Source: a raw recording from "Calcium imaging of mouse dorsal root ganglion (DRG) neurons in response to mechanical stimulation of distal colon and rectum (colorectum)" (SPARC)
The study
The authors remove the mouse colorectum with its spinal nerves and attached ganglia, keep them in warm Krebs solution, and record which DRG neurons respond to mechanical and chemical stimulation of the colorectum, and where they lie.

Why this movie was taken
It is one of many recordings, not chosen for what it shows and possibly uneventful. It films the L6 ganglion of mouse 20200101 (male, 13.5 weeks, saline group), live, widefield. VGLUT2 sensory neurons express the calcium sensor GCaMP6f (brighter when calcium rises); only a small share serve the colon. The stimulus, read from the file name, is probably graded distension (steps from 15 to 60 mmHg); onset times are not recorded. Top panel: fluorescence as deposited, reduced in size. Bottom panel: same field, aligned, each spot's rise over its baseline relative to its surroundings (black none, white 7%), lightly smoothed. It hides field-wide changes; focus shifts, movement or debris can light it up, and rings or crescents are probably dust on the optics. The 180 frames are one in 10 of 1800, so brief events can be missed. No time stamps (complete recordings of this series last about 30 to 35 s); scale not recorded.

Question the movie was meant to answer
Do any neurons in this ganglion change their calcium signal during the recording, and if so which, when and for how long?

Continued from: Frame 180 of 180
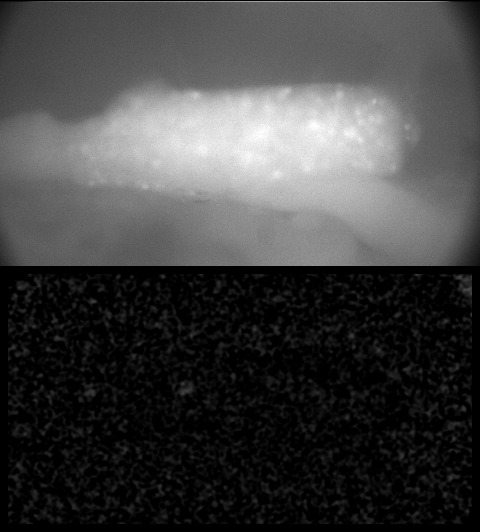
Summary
Distension opens mechanically gated channels in colorectal afferent endings. Spikes that reach the soma in the L6 ganglion open voltage-gated calcium channels, brightening GCaMP6f until pumps and buffers clear the calcium. Times assume a 30–35 s recording.

A soma beside the bright cluster near the blunt end rose three times: frames 4–30 (1–6 s), 40–71 (7–14 s) and 80–111 (13–22 s), by nearly 5% in the first and just under 4% in the others, each ending in a graded fall of about 0.5–0.7 s. The first and largest came while the ganglion lay still. In the later two the tissue shifted slightly a few frames beforehand and then held its position. A neighbour toward the upper edge rose in the same periods and sagged within them; a soma at the opposite shoulder rose mainly in the first.

At frame 116 (19–23 s) the ganglion shifted and defocused, crept farther for about 5 s, then sprang back at frames 144–145 (24–28 s). Edges, holes and patches then were mostly optical. The main neuron was still raised on its return to focus and decayed by about frame 150 (25–29 s), then stayed quiet to the end.

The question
Yes, for a few neurons. The one beside the bright cluster raised its calcium three times for about 5 s each (frames 4–30, 40–71, 80–111), and probably a fourth time during frames 116–149, whose onset and size cannot be read. I hold the three rises with good confidence: the first had no movement, the others start after the tissue has shifted and change while it holds still, and in a second distension recording of this ganglion, at another focal layer, a soma at the matching place rose in four episodes. The neighbour toward the upper edge and the shoulder soma are likely; a pair in the end cluster is only a candidate. Most somata showed no local rise, though brief or field-wide changes would be missed. The movie itself cannot say that distension caused the rises.

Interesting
1. Tissue shifts begin near frames 37, 76 and 116, about 7 s apart, and each is held for about 29–30 frames, or 5 s; a small shift near frame 27 could end a first period. Four 5 s steps of 15, 30, 45 and 60 mmHg, used in a closely similar preparation [PMC6513768], would fit. I am confident of the timing and fairly confident of the cause; rhythmic contraction is the rival. Recording pressure would decide it. Blocking contraction with nifedipine would help, but it also blocks neuronal L-type calcium channels, so spikes should be recorded too.

2. If these are the steps, the main neuron already responds to the lowest pressure, as a low-threshold afferent would. In a recording with fluid flow over the mucosa, at another focal layer, a soma at the matching place also rose by 6–8%. Responding to both distension and flow is the muscular-mucosal profile described in L6 [PMC6513768]. My confidence is moderate, because the same cell must be matched across layers and flow may also raise pressure. Repeating both stimuli in one focal plane, with pressure recorded, would test it.

3. The ganglion moves most in the last period and releases abruptly, perhaps because the colon pulls on the nerve at the highest pressure. Movement is certain, its source is not. A calcium-insensitive fluorophore in the same neurons, imaged at several depths, would separate calcium from defocus and could reveal high-threshold neurons, which in other L6 ganglia cluster caudally [PMC6513768] and could have been hidden here.

